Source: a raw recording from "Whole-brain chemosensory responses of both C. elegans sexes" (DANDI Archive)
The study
Adult C. elegans of both sexes (NeuroPAL strain with GCaMP6s in all neuronal nuclei) are held in the U-shaped trap of a microfluidic chip. Food, pheromone, odour, salt, osmotic and toxic cues flow past the nose in random order, each for 15 s followed by 45 s of buffer, to compare chemosensory responses across the brain between the sexes.

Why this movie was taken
It is one recording of many, not chosen for what it shows, and may be uneventful. One adult male (20220403_m1) receives 800 mM sorbitol (osmotic stress) from 15.0 to 30.1 s, its first presentation in the recording; buffer flows before and after. Left panel: whole field, head on the left (nose up), tail on the right, mid-body out of view; green is GCaMP6s (brighter means more calcium), magenta a calcium-insensitive red marker of neuronal nuclei; 0.4 µm per pixel. Right panel: the same head enlarged 2x, GCaMP6s alone in gray. Small specks along the body can be gut autofluorescence. The 160 frames span 0 to 59.77 s, about 0.38 s apart. Each is a maximum projection of 23 smoothed spinning-disk confocal planes, so nuclei at different depths can overlap. Contrast is fixed; motion and bleaching are uncorrected; the picture may be rotated or mirrored. Neurons are not labelled by name.

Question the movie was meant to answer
Does calcium in the head or tail neuronal nuclei change around the sorbitol delivery, and if so where, when and in which direction?

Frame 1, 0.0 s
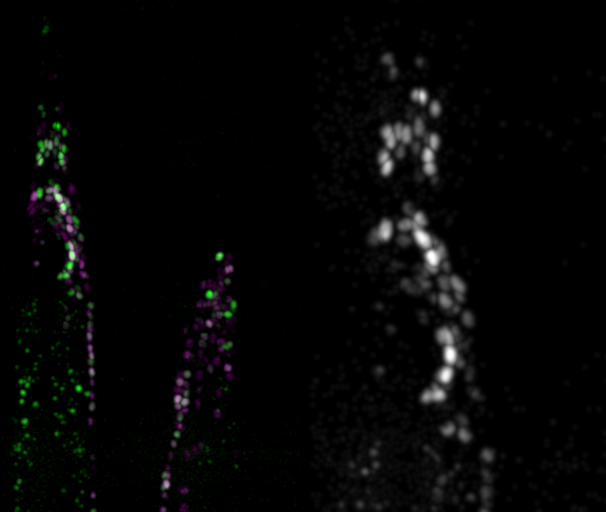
This adult male's nervous system is resting in buffer, 15 s before sorbitol reaches his nose. Head neurons cluster in ganglia around the pharynx: an anterior group lies ahead of a nucleus-poor gap, probably where the nerve ring's neurites run, and denser ganglia behind it curve along one side and lead into a single-file row, probably the ventral nerve cord. In the tail, red-marked nuclei crowd together, as expected from the many male-specific neurons serving the rays and copulatory organs.

In other work, amphid sensory neurons, especially ASH, detect high osmolarity through cilia at the nose. ASH depolarises, calcium enters, and its synapses drive interneurons such as AVA towards reversal. Nuclear GCaMP6s follows that calcium with some lag and smoothing. The experiment asks which neurons respond to 800 mM sorbitol; tail neurons would most likely be recruited indirectly, since the stimulus is aimed at the nose.

At baseline, GCaMP6s is uneven: several nuclei just behind the gap and at the back of the head ganglia are bright, while only a few tail nuclei stand out among many dominated by the red marker. One frame cannot separate high resting calcium from stronger expression or overlapping nuclei, so these levels are the reference for later changes.

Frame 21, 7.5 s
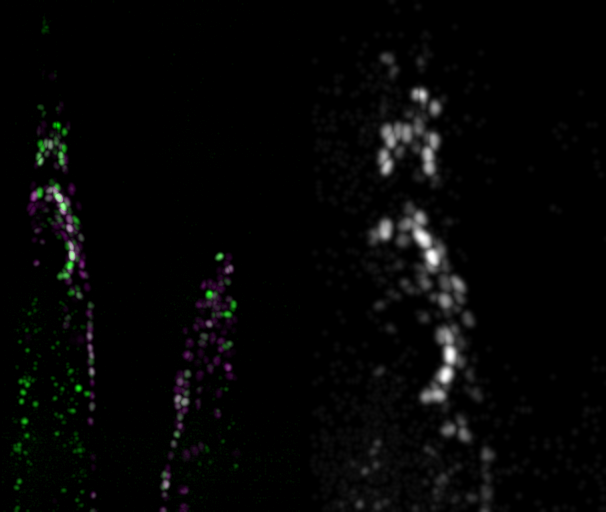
The male's nervous system stays in its resting state, still in buffer with sorbitol 7.5 s away, and no head or tail neuron shows a calcium change that stands out on its own. The brightest neurons behind the presumed nerve ring and at the back of the head ganglia hold their GCaMP6s level throughout, as do the anterior group and the few bright neurons nearer the tail tip. Their brightness is therefore not a brief transient caught at the first frame. It more likely reflects strong reporter expression or sustained calcium, which this movie still cannot separate. In the cluster at the base of the tail, probably the preanal ganglion, one neuron flares and fades around 2 s and another starts to dim, but the calcium-insensitive marker changes with them, so the tissue there is probably shifting in depth.

In other whole-brain recordings, immobilised worms often show spontaneous, coordinated shifts among reversal and forward command neurons over tens of seconds. None is evident here, though 7.5 s is too short to rule out such cycling and small changes could be hidden in the projection. The neurons barely move sideways, but that says nothing about depth, so any change after 15 s has to be judged against the marker.

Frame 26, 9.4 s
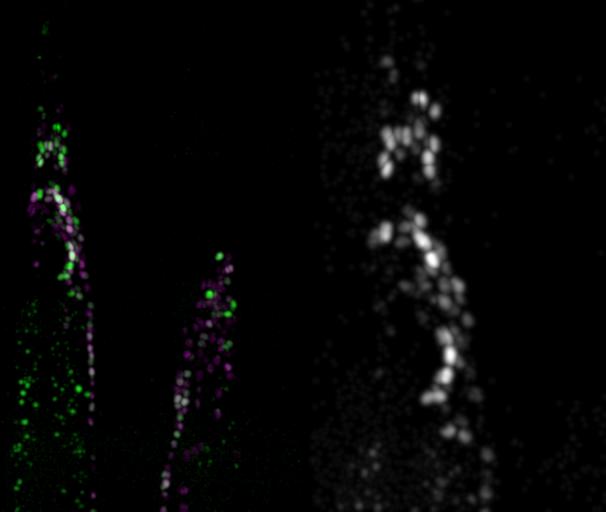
The male's head neurons stay at their resting calcium level, still in buffer about 5.6 s before sorbitol. The bright neurons behind the presumed nerve ring, those at the back of the head ganglia, the anterior group and the few bright neurons near the tail tip all hold their GCaMP6s levels. Faint neurons inside the head ganglia waver only within frame-to-frame flicker. In the cluster at the tail base, GCaMP6s and the calcium-insensitive marker go on fading together, which fits slow settling in depth better than calcium leaving those neurons.

The head does pull back very slightly from about 8.6 s: the anterior neurons and those just behind the nerve ring shift roughly 0.5 µm tailward, those at the back of the ganglia much less, and the tail does not follow. This gradient suggests slight shortening of the head rather than drift of the whole animal, probably from weak head-muscle or pharyngeal activity, though passive settling in the trap is possible. No visible calcium change accompanies it, so small movements like this need not mark a shift in neural state, and faint neurons may flicker as they change depth.

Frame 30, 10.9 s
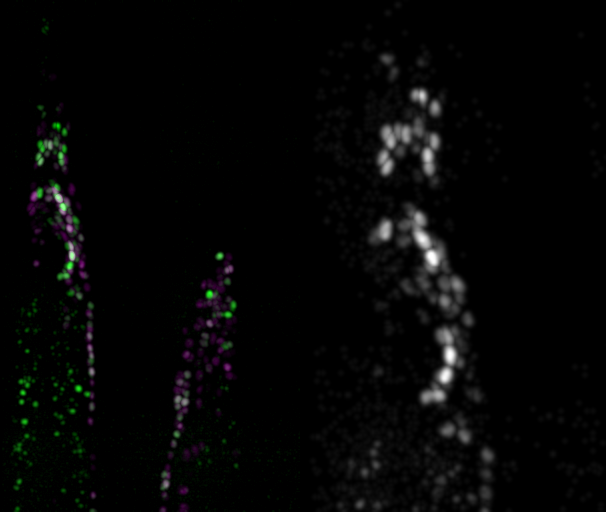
The male's neurons remain at rest, still in buffer about 4 s before sorbitol. The bright neurons on both sides of the presumed nerve ring, those at the back of the head ganglia and the few bright neurons near the tail tip show no sustained GCaMP6s rise or fall beyond flicker. The tail-base cluster still dims slightly in both GCaMP6s and the calcium-insensitive marker, so its slow depth drift continues.

The head now relaxes from its slight pull-back. From about 10.1 s the anterior neurons move noseward by about 0.6 µm, those just behind the nerve ring almost as far, and the back of the ganglia and the tail much less. This reverses the earlier gradient, so passive one-way settling, which I had left open, becomes less likely. A brief, weak contraction of head muscle or pharynx, followed by elastic recoil, probably explains it better, although muscle activity is not imaged here. Small head movements thus occur without the stimulus, and a similar twitch after 15 s would not by itself indicate an osmotic response.

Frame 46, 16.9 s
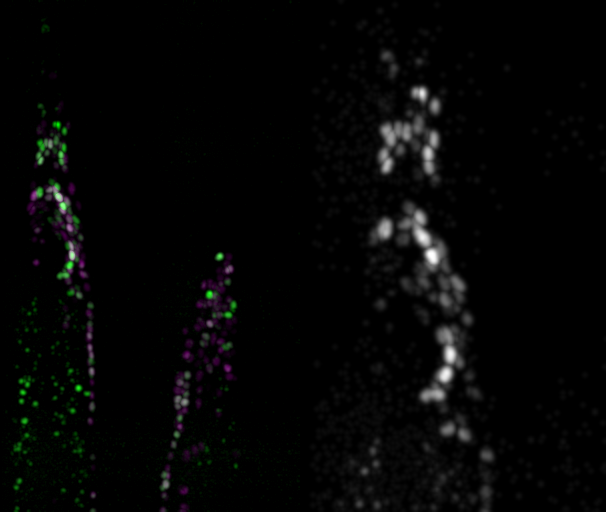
Sorbitol delivery began at 15.0 s, and by 1.9 s later one head neuron may just be starting to change: a dim neuron just behind the presumed nerve ring, beside the bright front of the posterior ganglia, gains perhaps 40% in GCaMP6s between about 16 and 16.9 s. The change is too recent to call a response. The bright neurons on both sides of the nerve ring, those at the back of the head ganglia and the few bright neurons near the tail tip hold their levels across the switch.

In other work the osmosensory cilia respond within seconds of the cue, but here sorbitol must first displace buffer at the nose, and nuclear GCaMP6s lags calcium entry at the cilia and synapses. An onset this soon after the switch could be fast sensory drive or tissue moving as the fluid changes; the calcium-insensitive marker has barely begun to change and cannot yet decide.

The anterior neurons lie only about 0.3-0.4 µm further noseward than at 10.9 s, with less shift at the rear. Part of that was present before sorbitol, so it need not be avoidance.

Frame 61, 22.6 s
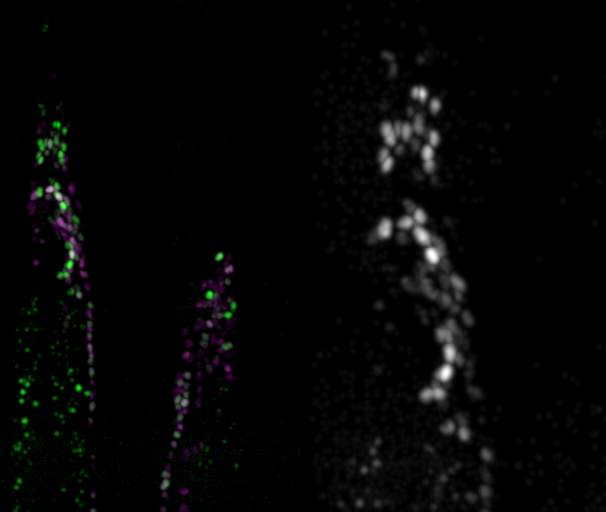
As sorbitol flows, the head tissue shifts in depth, and one neuron becomes a candidate osmotic response within that shift. The neuron just behind the presumed nerve ring, beside the bright front of the posterior ganglia, climbs steeply in GCaMP6s through 18-19.5 s to about two and a half times its level before sorbitol by 22.6 s. A slow rise starting within a few seconds of the switch would fit calcium entry and nuclear lag, in a sensory neuron or an interneuron it drives. Its calcium-insensitive marker, however, rises steeply at the same moment, so displacement of the nucleus explains much of the gain, perhaps all of it.

The rest of the head supports movement. The marker strengthens several-fold in neurons deep in the middle ganglia while it weakens in the anterior group, which also loses a little GCaMP6s. The brightest neuron at the rear of the ganglia fades by at least a fifth, and a dim neighbour of the candidate loses both signals. Neurons gaining and losing both signals together are what tissue tilting through the optical planes would produce. Neurons rich in GCaMP6s but poor in marker hold steady, which argues against a broad calcium response.

Tail neurons show no clear change.

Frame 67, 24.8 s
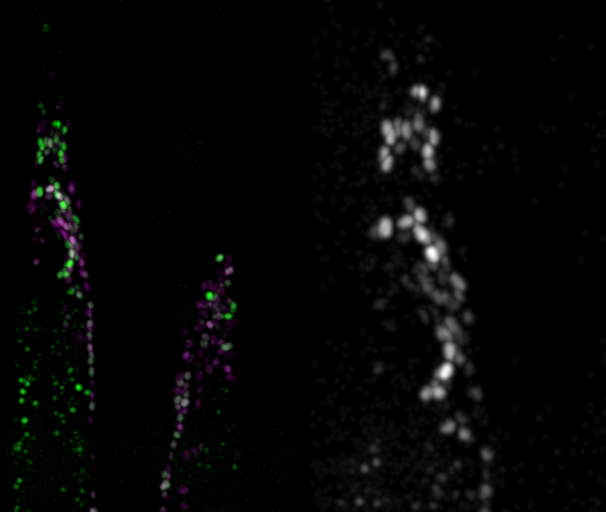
The candidate neuron is at its peak: with sorbitol still at the nose, the neuron beside the bright front of the posterior ganglia shows no further rise in GCaMP6s. In other work, ASH answers a hyperosmotic pulse with a calcium peak that relaxes to a plateau, followed by a second transient when the cue is withdrawn (PMC6062085). A level stretch alone is compatible with that, but position cannot name the cell.

The depth shift continues and now reaches the ventral cord and the tail. In the row leading away from the head, one neuron begins to brighten, with GCaMP6s and the calcium-insensitive marker rising together, and a tail flank neuron site does the same. A very faint neuron also emerges on the outer flank just behind the presumed nerve ring, growing gradually along with its marker, so it is probably coming into better view. The brightest rear-ganglion neuron keeps fading. Such coupled changes in head, cord and tail suggest movement through much of the body more readily than a sensory circuit being recruited.

The head neurons move noseward by only about 0.3 µm. Neurons in the anterior group that carry little marker, and the bright neurons near the tail tip, show no clear calcium change.

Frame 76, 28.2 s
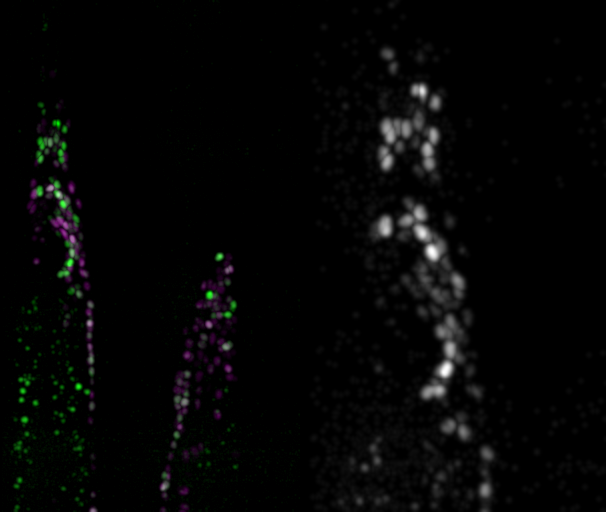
With sorbitol still at the nose, the candidate neuron beside the bright front of the posterior ganglia starts to lose GCaMP6s. It is still well above its resting level at 28.2 s, about 10 s after it brightened, but has given up roughly a third of its gain. A decline before washout could be sensory adaptation or the nucleus moving on in depth; its marker is too bright to separate these.

Meanwhile other sites strengthen. The cord neuron near the head brightens to about three times its level before sorbitol, the tail flank site keeps rising, and the very faint outer-flank neuron grows clearer. At all three the calcium-insensitive marker climbs as well, and the brightest rear-ganglion neuron loses both signals, so movement through the optical planes remains the simplest reading.

One faint neuron on the rear flank of the head ganglia is a possible exception: from about 26 s its GCaMP6s rises by roughly half while its marker gains only about a tenth. It is dim and two shapes overlap there, so it is only a weak candidate for a late calcium rise.

The head moves noseward by another 0.2-0.3 µm and the tail tip by about 0.4 µm, with no obvious withdrawal.

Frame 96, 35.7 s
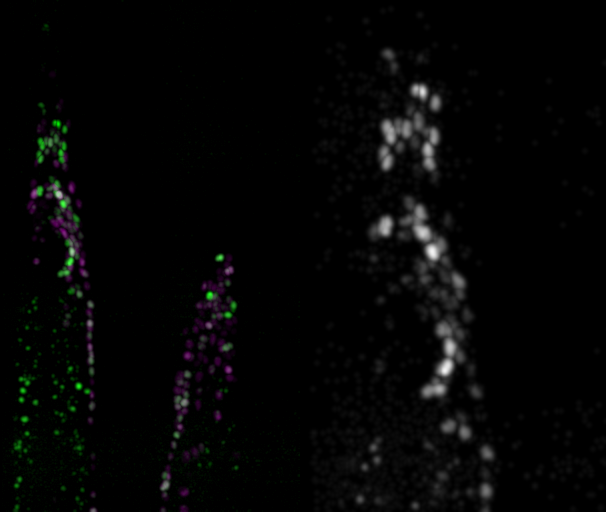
The tissue reaches its furthest displacement around 31-32 s, just after buffer returns at 30.1 s, and then begins to come back. The candidate neuron had already lost more than half of its gain by the switch; it goes on falling without a break and is near its resting level by 33-35 s. Its calcium-insensitive marker falls steeply over the same seconds. The decline therefore cannot be credited to washout, and no second transient appears of the kind ASH shows when an osmotic cue is withdrawn (PMC6062085).

The other sites turn together. The cord neuron near the head, the outer-flank neuron and the tail flank site peak at about 31-33 s and then dim in both GCaMP6s and marker. The brightest neuron at the rear of the ganglia is at its lowest near 33 s, close to 60% of its starting level, and is recovering by 35.7 s; the brightest neuron at the front of the ganglia dips less and recovers sooner. This common turning point fits returning tissue better than separate calcium responses. The weak rear-flank candidate also peaks near 32 s and eases slightly, with a smaller marker change.

A faint neuron beside the bright outlying one on the opposite flank becomes slightly clearer as its marker recovers, which gives little support for an off-response.

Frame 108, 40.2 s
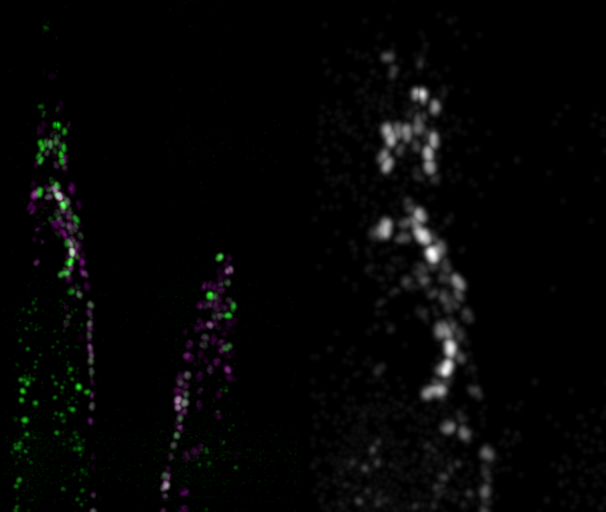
The male's head is recovering from the shift that began during sorbitol: 10 s into buffer, neurons that had dimmed brighten again and those that had brightened fade, with GCaMP6s and the calcium-insensitive marker mostly changing together. The brightest rear-ganglion neuron regains much of its signal, while the cord neuron near the head and the very faint outer-flank neuron decline, the latter to barely detectable by 40.2 s. The candidate neuron beside the bright front of the posterior ganglia stays low with no second rise. The possible off-responder on the opposite flank does not strengthen.

In the tail, the flank site finishes fading as neurons in the tail-base cluster, probably the preanal ganglion, brighten from about 36 s. Their marker climbs strongly as well, so this too looks like tissue coming into view.

The head pulls back by roughly 0.4-0.5 µm around 37.2 s, recovers by about 39 s, and pulls back again at 40.2 s, while the rear of the ganglia moves less and the tail does not follow. These reversible twitches resemble those before sorbitol, so they are probably ongoing muscle or pharyngeal activity rather than avoidance.

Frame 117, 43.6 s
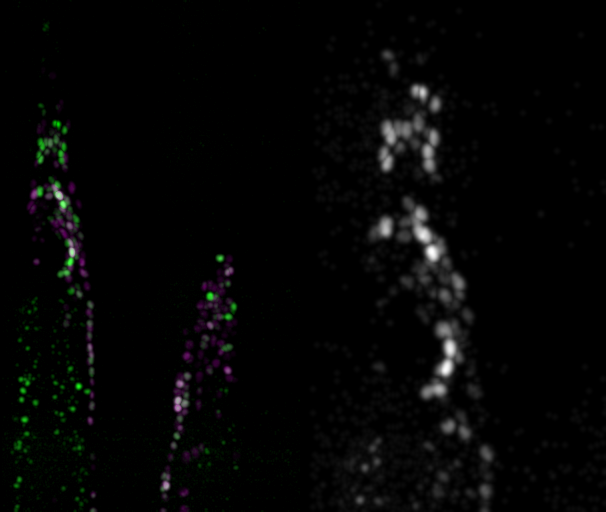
The male's head keeps settling back about 13 s after buffer returned, with no neuron showing a calcium rise or fall separable from that movement. The brightest rear-ganglion neuron is almost back to its starting level and some mid-ganglion neurons regain GCaMP6s along with their calcium-insensitive marker. The candidate beside the bright front of the posterior ganglia shows no rebound. The possible off-responder on the opposite flank remains visible without a steady increase, so it gains little support.

The head relaxes from its 40.2 s pull-back: by 41.4 s the anterior neurons have begun moving noseward, reaching about 0.4 µm, those behind the presumed nerve ring a little less, and the rear less again. This again suggests a small muscle or pharyngeal contraction and recoil.

In the tail, the base cluster is still brightening, and some of its neurons roughly double in marker as well as GCaMP6s. The bright neurons closer to the tail tip hold their level. Local tissue movement explains that contrast more simply than calcium entry confined to the cluster.

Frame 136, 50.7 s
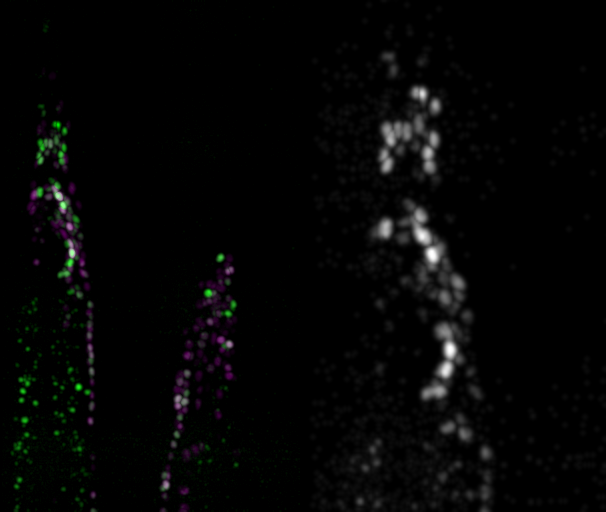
The male's tail makes its largest movement so far, about 17 s after buffer returned. From about 46.6 to 48.9 s, neurons in its interior and along one flank shift roughly 1 µm toward the tip, and some reach nearly 1.5 µm by 51 s, while the most terminal neuron barely moves. That uneven shift suggests local deformation, probably from body-wall, sex-muscle or defecation-muscle activity, though muscle is not imaged and passive slippage is possible.

A flank neuron becomes conspicuous within about 1.5 s of the start, more than doubling in GCaMP6s by 48.1 s and fading slowly to 50.7 s. The calcium-insensitive marker rises even more there, and a neighbouring red-marked neuron appears at the same moment, so tissue changing depth or overlap explains it better than calcium entry alone. Motor or sensory activity linked to the movement could still contribute, but the timing gives little support for a sorbitol response. The tail-base cluster begins to dim again.

In the head, the osmotic candidate shows no rebound. The head shifts tailward by about 0.3 µm, and several mid-ganglion neurons brighten together with their marker, further undoing the change seen during sorbitol. Bright neurons hold or finish regaining their signal.

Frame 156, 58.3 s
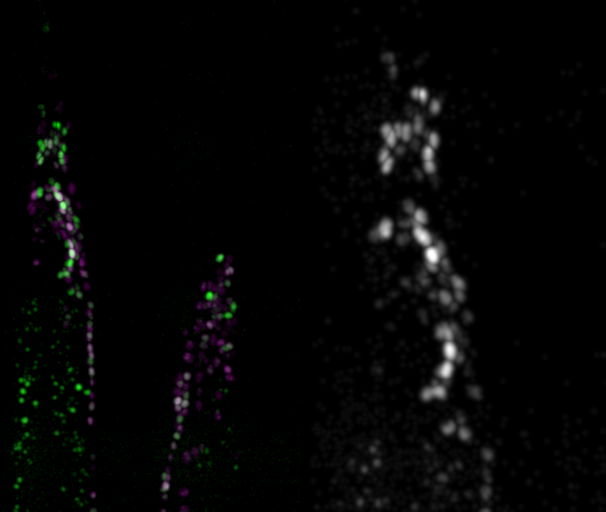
The male's tail recoils while his head stays settled, 28 s after buffer returned. From about 53.4 to 56.4 s, interior and flank tail neurons move roughly 0.8-1 µm back away from the tip and then hold to 58.3 s; the terminal neuron makes only a small, brief excursion. This largely undoes the earlier shift, so a local muscle contraction followed by relaxation now seems more likely than one-way slippage, though muscle is not imaged. The flank neuron that became conspicuous during that shift is dimmer by 58.3 s in both GCaMP6s and the calcium-insensitive marker, although its marker stays above its level before the movement, so the tissue has not fully returned. This strengthens the case for a change in depth over calcium entry.

In the head, the marker pattern is now close to what it was before sorbitol. The osmotic candidate has not rebounded, and the bright neurons hold their calcium levels. The faint neuron beside the bright outlying one persists without a clear climb; a faint neuron near the rear looks slightly clearer, within earlier flicker. No head or tail response can be separated from movement, apart from one weak, unproven rear-flank candidate.

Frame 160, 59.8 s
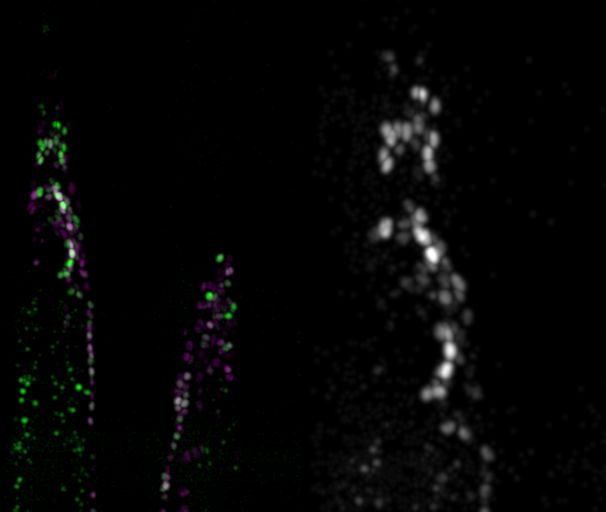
The male ends the recording at rest in buffer, almost 30 s after sorbitol left, and no head or tail neuron shows a convincing calcium change over this last 1.5 s. The bright neurons on both sides of the presumed nerve ring, those at the back of the head ganglia and the few bright tail neurons hold their GCaMP6s levels, and neither head nor tail moves appreciably. The faint neuron near the rear that looked clearer at 58.3 s is weaker by 59.8 s, after wavering in between, so its brightening was probably flicker. The osmotic candidate has still not rebounded.

Across the movie, the most conspicuous head neuron brightened within about 2-4 s of sorbitol, peaked, and began to fade about 5 s before washout. Its calcium-insensitive marker rose and fell with it, and head, cord and tail neurons showed the same coupling in both directions, so displacement in depth is the better explanation and an osmotic calcium response is not shown. A faint rear-flank neuron, whose GCaMP6s rose more than its marker, is the only remaining candidate and a weak one. Tail changes accompanied local movement. Repeat presentations, tracked in three dimensions and corrected by the marker, would test whether any response is real.

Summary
In other work, hyperosmolarity at the nose excites amphid sensory neurons, chiefly ASH, which drive reversal interneurons. Nuclear GCaMP6s reports the calcium with a lag. This male's head neurons rested in buffer until 15 s, with stable levels and a small head retraction and recovery (about 0.6 µm, 8.6-10.9 s), while a tail-base cluster slowly dimmed in both GCaMP6s and the calcium-insensitive marker.

The main event during sorbitol is a shift of the tissue in depth. From about 16-17 s the marker pattern in the head changes, reaches its extreme at 31-32 s, just after buffer returned at 30.1 s, and mostly recovers by about 50 s. The head also moves about 1 µm noseward. GCaMP6s follows the marker at most sites. A neuron just behind the presumed nerve ring brightens from 16-17 s, peaks at 21-25 s and is already declining before washout. An outer-flank neuron, a ventral cord neuron near the head and a tail flank site rise to a peak at about 31-33 s, while the brightest rear-ganglion neuron falls to about 60% and recovers. Neurons rich in GCaMP6s but poor in marker barely change.

After washout the head twitches by about 0.5 µm, the tail-base cluster brightens in both signals (36-45 s), and the tail deforms by 1-1.5 µm and recoils (46.6-56.4 s).

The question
Only in part. GCaMP6s does change around the delivery: up just behind the nerve ring, on the outer flank, in the anterior ventral cord and on the tail flank, and down in the brightest rear-ganglion neuron and parts of the middle ganglia (compare 10.9, 22.6, 31 and 43.6 s). At these sites the calcium-insensitive marker changes too, usually in the same direction, so the changes cannot be assigned to calcium. In a second male given sorbitol, a neuron in the matching position also rises and falls with its marker, and begins before delivery, which further weakens the main candidate. In ASH recordings from other work, calcium peaks, relaxes to a plateau and rises again when the cue is removed (PMC6062085); no such second transient is seen here. One faint rear-flank neuron gains about 60% in GCaMP6s against 15-20% in marker between 26 and 32 s, a weak candidate only. No tail neuron responds convincingly. Absence of a clear response in a depth projection does not show that ASH was silent.

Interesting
1. Head, cord and tail shift in depth soon after sorbitol begins and largely recover after it leaves. A second sorbitol-treated male shows a similar head shift that reverses within a few seconds of washout. A low-salt worm also shifts at the switch, though it recovers much later, and a weak-odour worm shifts at other times. The movement is therefore not specific to sorbitol, though its recovery after washout may be. Muscle, osmotic water loss, or the flow, viscosity or refractive index of the dense solution could cause it. I am confident of the displacement, unsure of the cause. Buffer-to-buffer switches, viscosity- and index-matched solutions and osmosensation mutants would separate these.

2. The faint rear-flank neuron is the one place where GCaMP6s outpaces the marker. It could be a late, relayed response, or two overlapping neurons separating. Confidence is low. NeuroPAL identification, three-dimensional marker-ratio traces and repeat presentations in both sexes would test it, and silencing ASH would show whether any drive passes through that neuron.

3. The head twitches before and after sorbitol, and the tail deforms and recoils later, without a clear calcium change. They may reflect spontaneous pharyngeal, body-wall, sex-muscle or defecation activity. I am confident of the movements, not of their source. Muscle GCaMP with brightfield imaging, and longer recordings to look for the defecation rhythm, could separate these.

